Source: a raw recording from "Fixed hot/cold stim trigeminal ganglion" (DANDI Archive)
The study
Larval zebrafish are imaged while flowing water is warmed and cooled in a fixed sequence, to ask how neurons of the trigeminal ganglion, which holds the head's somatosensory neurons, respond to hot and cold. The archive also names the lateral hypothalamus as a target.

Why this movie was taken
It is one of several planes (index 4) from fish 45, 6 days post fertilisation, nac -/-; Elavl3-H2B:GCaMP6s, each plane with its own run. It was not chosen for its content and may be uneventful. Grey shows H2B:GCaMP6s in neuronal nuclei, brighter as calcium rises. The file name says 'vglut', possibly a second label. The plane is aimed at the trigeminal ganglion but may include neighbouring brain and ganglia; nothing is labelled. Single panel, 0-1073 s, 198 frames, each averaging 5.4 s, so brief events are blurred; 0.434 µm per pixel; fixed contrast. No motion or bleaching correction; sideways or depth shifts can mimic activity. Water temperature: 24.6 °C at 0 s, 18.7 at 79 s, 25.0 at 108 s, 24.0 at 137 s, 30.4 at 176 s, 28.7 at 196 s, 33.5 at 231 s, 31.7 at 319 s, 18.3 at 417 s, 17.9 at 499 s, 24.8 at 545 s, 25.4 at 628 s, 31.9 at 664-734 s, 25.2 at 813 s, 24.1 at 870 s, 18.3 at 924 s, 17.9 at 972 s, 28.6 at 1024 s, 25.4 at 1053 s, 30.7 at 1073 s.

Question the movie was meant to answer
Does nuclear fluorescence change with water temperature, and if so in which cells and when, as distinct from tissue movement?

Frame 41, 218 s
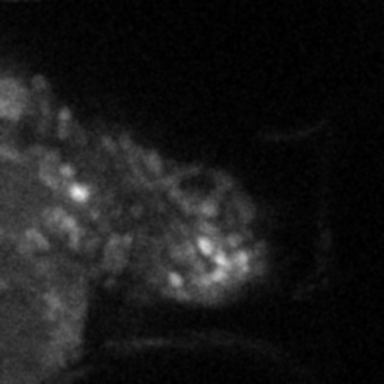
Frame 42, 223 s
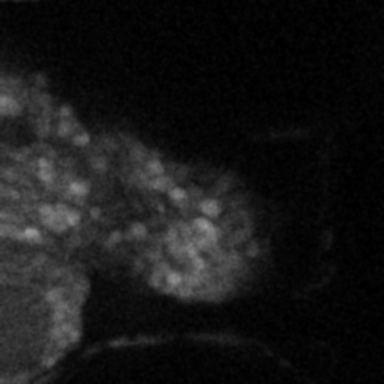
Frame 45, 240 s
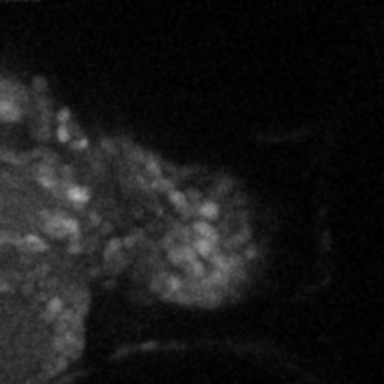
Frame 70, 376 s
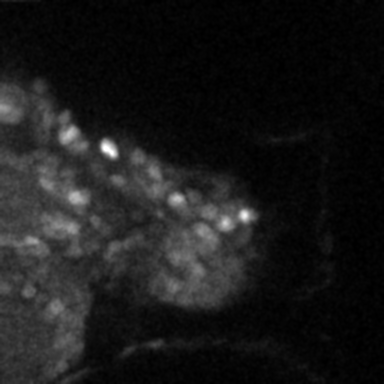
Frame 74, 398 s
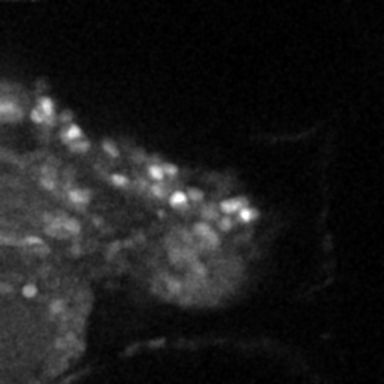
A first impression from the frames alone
A stereotyped group of ganglion neurons fires in volleys that end too fast for ordinary nuclear calcium decay. Seen: several nuclei in the same crescent light up together at 218, 240, 272, 686, 703, 893 and weakly 1062 s, and are close to rest in the next 5.4 s frame where the plane is stable (272 to 278, 703 to 708, 893 to 899 s). The crescent at 218, 272 and 703 s has nearly the same layout although the focal depth differs. Five of the seven come in water near 32-33 °C, but 893 s is about 21.6 °C. Known: nuclear GCaMP6s decays slowly, and cold-recruited cells in this movie take tens of seconds to fade. Inference: either these are very short, small calcium events in a coupled or commonly driven population (mechanosensory volleys during struggles, efferent-linked or heat-triggered bursts), or a transient optical displacement contributes. No known thermal code predicts brief all-together volleys with silence between them in constant heat.

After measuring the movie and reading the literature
Warm water brings group bursts in head ganglion
In three larval zebrafish, a cluster of nerve cells in a ganglion near the ear brightened together within 5 seconds and soon dimmed, and 56 of 62 such bursts came in warm water; whether heat, swimming or water flow causes them was not tested.

Three things cannot be tested here: what drives the volleys, which ganglion this is, and whether the cells fire together on a scale finer than 5.4 s.

What is seen: in a rounded ganglion beside the ear capsule, a fixed set of nuclei brightens within one frame and soon dims. All seven events the first reader listed are real and are seven of the eight strongest in that region. They share one layout (r 0.75-0.91, against 0.02-0.16 in quiet frames).

At 272 and 703 s the field moves 0.3 px or less while the crescent rises by 144 % and 81 % and the rest of the ganglion stays flat. That is not tissue movement. Other events are less clean: shift exceeds 0.5 px at 30 of 62 volleys. Averaging 13 raw frames could not create the brightening, but it can make sequential firing look simultaneous and hide short movements.

Volleys appear in all six movies, from three fish. At least three quarters of the marked nuclei take part in 55 of 62, and in 38 of 45 when the selecting events are left out. Fish 53 is weak (2 of 5), and single nuclei sometimes rise alone.

Of 62 volleys, 56 fall in warm water, which fills about a third of the time. Every main warm block contains one (12 of 12); 1 of 12 cold blocks does. Brief spiking elsewhere in the field is not concentrated in heat in this way. Since all runs share one schedule, the fair test gives p 0.025, or 0.040 with one plane per fish. Fish 59 depends on the cut: 16 of 19 above 26 °C, 13 of 19 above 28 °C. Six volleys fall outside warm water, so heat is not strictly required.

The kinetic paradox is not supported. Isolated events keep 18 % in the next frame and none after. A brief burst with the 2.1 s decay fitted for this indicator in larvae (PMC7694941) predicts about 28 % and 2 %. A cruder pixel analysis gave slower decay, which argues further against 'too fast'.

The cause is inferred. Position suggests the anterior lateral line ganglion (PMC5868122), whose afferents sense water motion; some such signal survives during swimming (PMC8530527). Warm water provoking movement is therefore my leading account, but below even odds: tissue shift at volleys is not larger than in quiet warm frames (p 0.30), and brain co-activation is weak. Flow transients (coincidence across runs p 0.022) and heat-gated bursting remain open.

The nearest paper opened, PMC10423815, images these ganglia without temperature. What is left as new is the association of group volleys with warmth in three fish.

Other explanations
1. EXTERNAL FLOW TRANSIENTS from mixing hot and cold water, felt by the same afferents. For: volleys coincide across the six runs more than jitter predicts (61 against 48.4, p 0.022). Against: weak within fish 45 (21 against 16.3, p 0.105); many fall on plateaus at differing times; cooling ramps give few. About 0.25.
2. HEAT-GATED GROUP BURSTING without movement, by coupling, efferents or direct thermal sensitivity. For: heat association specific to the ganglion, no motion excess. Against: 6 of 62 volleys outside warm water, one at 21.6 °C and one near 19-20 °C. About 0.2.
3. OPTICAL DISPLACEMENT OR Z-JUMP. For: shifts above 0.5 px at 30 of 62 volleys; 2-3 px around 218, 240 and 1062 s. Against: 32 of 62 have 0.5 px or less; only the crescent changes at 272 and 703 s; same layout across depths in fish 45. About 0.05 as a general explanation.
4. ANOTHER GANGLION (facial, statoacoustic, posterior trigeminal): about 0.35, identity only.
5. RED 'VGLUT' BLEED-THROUGH: a static label would not flash. About 0.01.

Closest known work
NEAREST: PMC10423815 (passages opened), calcium imaging of anterior lateral line, trigeminal and auditory afferents in larval zebrafish. Same ganglia; touch and sound responses and strong spontaneous trigeminal peaks of unclear source. No temperature stimulus or group volleys in the passages read. Left as new: the association of group volleys with warm water.
PMC8530527 (passages opened): lateral-line afferents keep some firing during swimming. The proposed mechanism; posterior ganglion, no heat.
PMC6947483 (passages opened): motor efference suppresses hair cells of one polarity more, so a subset stays active. No heat.
PMC5868122 (passages opened): anterior lateral line ganglion lies beside the trigeminal and receives dopaminergic fibres. Anatomy.
PMC7694941 (passages opened): H2B-GCaMP6s modelled with 1.5 s rise and 2.1 s decay; removes the kinetic paradox.
PMC12803470 (passages opened): water temperature alters larval swimming. Behaviour and brain only.
PMC9772181 (passages opened): vestibular ganglion neurons respond to head motion; a rival identity, no heat in the passages read.

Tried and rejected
Displacement as the general cause: rejected for the clean events (272, 703 and 893 s), not individually excluded for the 30 of 62 volleys with larger shifts.
Motion excess at warm volleys: none pooled (p 0.30); the main movie (0.78 against 0.40 px) and one plane (0.76 against 0.35) lean that way, other4, other6 and fish 59 lean the other, and fish 53 is near equal. An earlier whole-field version leaned higher at events in five of six movies.
Stronger heat p values (independent shifts 0.0004 or less; a hand Fisher combination near 0.0003): dropped, because all runs share one schedule; the common-shift p is 0.025-0.040.
Pixel-level decay: pooled ganglion F3/F2 was 0.505, interval 0.379-0.638, against fast decay. I treat it as including other cells firing in the box, but did not separate them. Nuclei elsewhere gave 0.73.
Brain co-activation: suggestive only.
Time-locking within fish 45: weak (p 0.105).
A final literature search was refused, limit reached.

